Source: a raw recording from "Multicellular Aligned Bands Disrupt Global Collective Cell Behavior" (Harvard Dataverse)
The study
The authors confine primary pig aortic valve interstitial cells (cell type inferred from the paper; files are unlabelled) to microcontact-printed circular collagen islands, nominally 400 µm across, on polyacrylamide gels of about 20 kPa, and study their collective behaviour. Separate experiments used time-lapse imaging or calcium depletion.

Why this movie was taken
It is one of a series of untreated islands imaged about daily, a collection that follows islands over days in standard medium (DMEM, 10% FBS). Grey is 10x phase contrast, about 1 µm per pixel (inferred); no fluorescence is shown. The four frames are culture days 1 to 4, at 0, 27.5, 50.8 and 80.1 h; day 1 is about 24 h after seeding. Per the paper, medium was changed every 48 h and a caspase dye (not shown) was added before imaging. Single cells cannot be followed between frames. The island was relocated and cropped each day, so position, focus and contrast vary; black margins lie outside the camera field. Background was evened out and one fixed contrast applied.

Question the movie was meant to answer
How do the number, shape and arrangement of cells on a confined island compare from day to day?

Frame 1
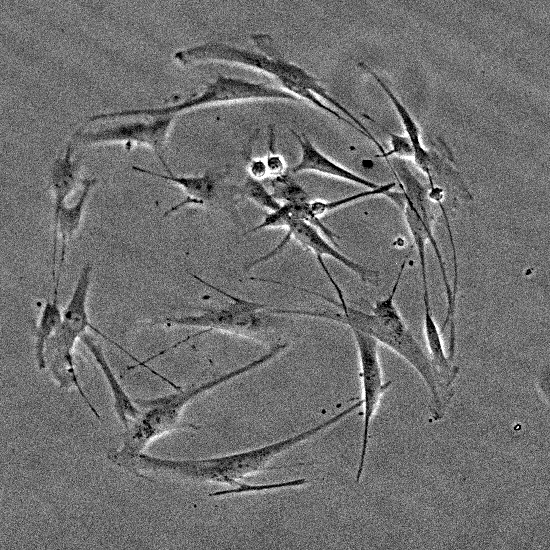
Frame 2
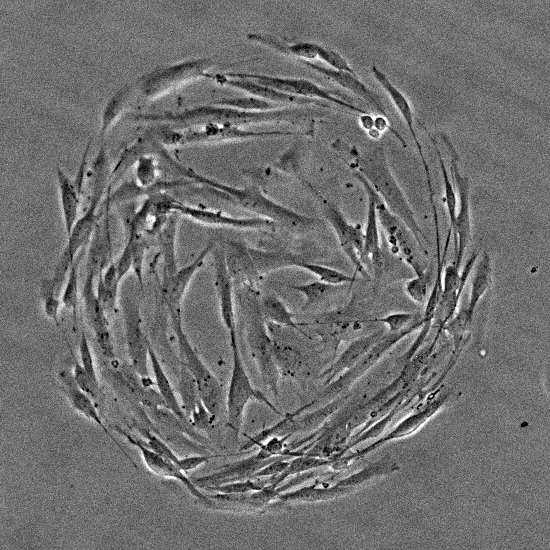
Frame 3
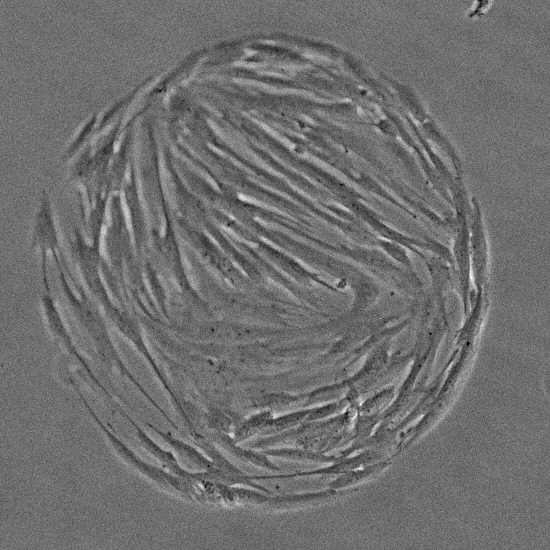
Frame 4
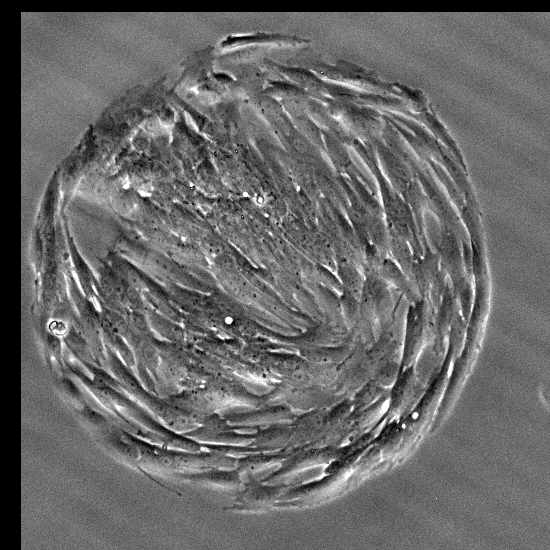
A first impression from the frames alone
The gap opens at a seam where interior spindles now meet the rim at a steep angle, after a large local reorientation. Frames: at 53 h, cells on the left flank were the left wing of the fan and ran nearly parallel to the adjacent rim. At 80 h, cells on the inner side of the gap run diagonally into the interior, a turn I judge at several tens of degrees, much more than the 10-15 degrees in the domain. The outer side of the gap is still tangential rim cells. The gap tapers to an apex at the rim, and its borders diverge from there. Inference: the gap may mark peeling between two contractile populations pulling in different directions. Equally, the fan-like convergence may have relocated along the rim to this apex, with the hole inside its splay. Either would explain why the hole is about 150 µm from the old focus. Simple cell loss could also leave it.

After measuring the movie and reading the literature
Cell sheet gap where inner cells meet rim
On one island, a small bare-looking patch on day 4 lies where inner cells, parallel to the rim cells a day earlier, now meet them at about 50 degrees; whether this turn caused the gap is unknown, and a rule-based check did not show that gaps in other islands favour such places.

What could not be tested comes first: the order of turn and gap, the forces, and whether the patch is truly bare. A rule-based test of whether gaps favour mismatched places was run and was null.

Valve interstitial cells on a printed disc form a tangential rim and, by day 3, an aligned interior band. On one island of one examined for this turn, a smooth patch of about 1,440 px appears by day 4 on the left flank. Its texture is close to that outside the island, and a fixed rule found no other such patch near the rim in that frame. A very thin cell remains possible.

The first reader's geometry holds. At 51 h the flank cells lay within 2 degrees of the neighbouring rim; at 80 h they met it at 48 degrees. The inner side turned about 43 degrees while the rim-side strand hardly changed. Registration shifts do not remove this, and a stable edge mark argues against rotation. The domain turned 16 degrees the other way, so the band seems to have widened to reach the rim, which is inference. Other sectors turned about 45 degrees without such a gap.

The winding test offered as a refutation did not refute: loops that clear the patch mostly give +1/2, although small loops and some settings give zero. The old focus did not move; steep mismatch stays at the upper left and a second patch is added by the gap.

Does it repeat? Holes or notches appear late in three of three other islands. With ten hand-placed sites, previous-day mismatch looked high (6-8 of 10 at or above the 75th percentile), but I placed them knowing the hypothesis. With 67 newly smooth patches chosen by rule in the same islands, the mean percentile was 53-54 against 51 by chance (p 0.21-0.37). The rule is not specific in low-contrast frames, so this is a weak negative, but it means the general association is not established.

Tension at a band end is still my leading reading, at about 0.4. Cell loss followed by inward swing, or enlargement of a weak spot seen on day 3, fit nearly as well.

The source paper could not be opened; its title names aligned bands and its data include traction with banding. I recall, unverified, that it reports detachment at band endpoints. The nearest paper opened describes holes at +1/2 defects in epithelial layers and models. What is left is one more instance in spindle cells, with the geometry seen and the cause open.

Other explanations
1. Gap first, turn second: a cell is lost and released neighbours swing inward. For: only the inner side turned, local mismatch beforehand 2 deg. Against: the turn reaches deep sites (61 to 24-28 deg) and occurs in other sectors without gaps. About 0.25.
2. Pre-existing weak spot: frame 3 has low-texture notches near (63,200) and a smooth pocket near (119,245), SD 1.6 vs background 1.7-1.8, which may have persisted or enlarged. About 0.2.
3. Thin cell covering the patch: not excluded in phase contrast. About 0.12.
4. Focus relocated along the rim: not supported. The mismatch peak at 230-260 deg remains on day 4 (60-86 deg) and a second is added at 200-210 deg (56-60 deg).
5. Dish rotation, focus or crop artefact: unlikely (rim strand unchanged, edge mark stable, turns of opposite sign). About 0.03.

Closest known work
Nearest paper opened: PMC13469578 (keyword passages): a multi-phase field model in which pairs of +1/2 defects concentrate strain and open holes, and which describes MDCK experiments where holes correlate with defects. Same: holes near +1/2 defects. Differs: epithelial or simulated, collective flow, no printed rim. Left as new: only a spindle-cell instance at a rim, on one island.
PMC10019763 (opened): C2C12 cells accumulate at stationary +1/2 defects and form crossed bilayers; not gap opening.
PMC8478414 (opened): confined fibroblasts on circular patterns; alignment, no hole opening in passages read.
PMC10334361 (source, could not be opened): same system; detachment at band endpoints as recalled.
PMC5789434 (not opened, abstract): confined nematics place 1/2 defects near the wall. PMC10112887 (not opened, abstract): simulated extrusion linked to defects.

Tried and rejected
Mismatch as a general predictor of gap sites: positive with hand-placed sites, null with rule-based sites (63 smooth patches p 0.12-0.17; 68 newly smooth patches p 0.19-0.32), so withdrawn. The rule finds the main gap and the large 24-1 holes but also low-contrast tissue. A first hole map was too permissive. Same-day mismatch is partly circular. Total winding near the rim was unstable. Large reorientation alone as predictor: rejected. Focus relocation: rejected. Sites from one island or repeated on two days are not independent. Processing: background division and fixed contrast change local contrast but not direction; daily cropping shifts position, and the angle survived the shifts tried; the 29 h sampling hides the order of events.

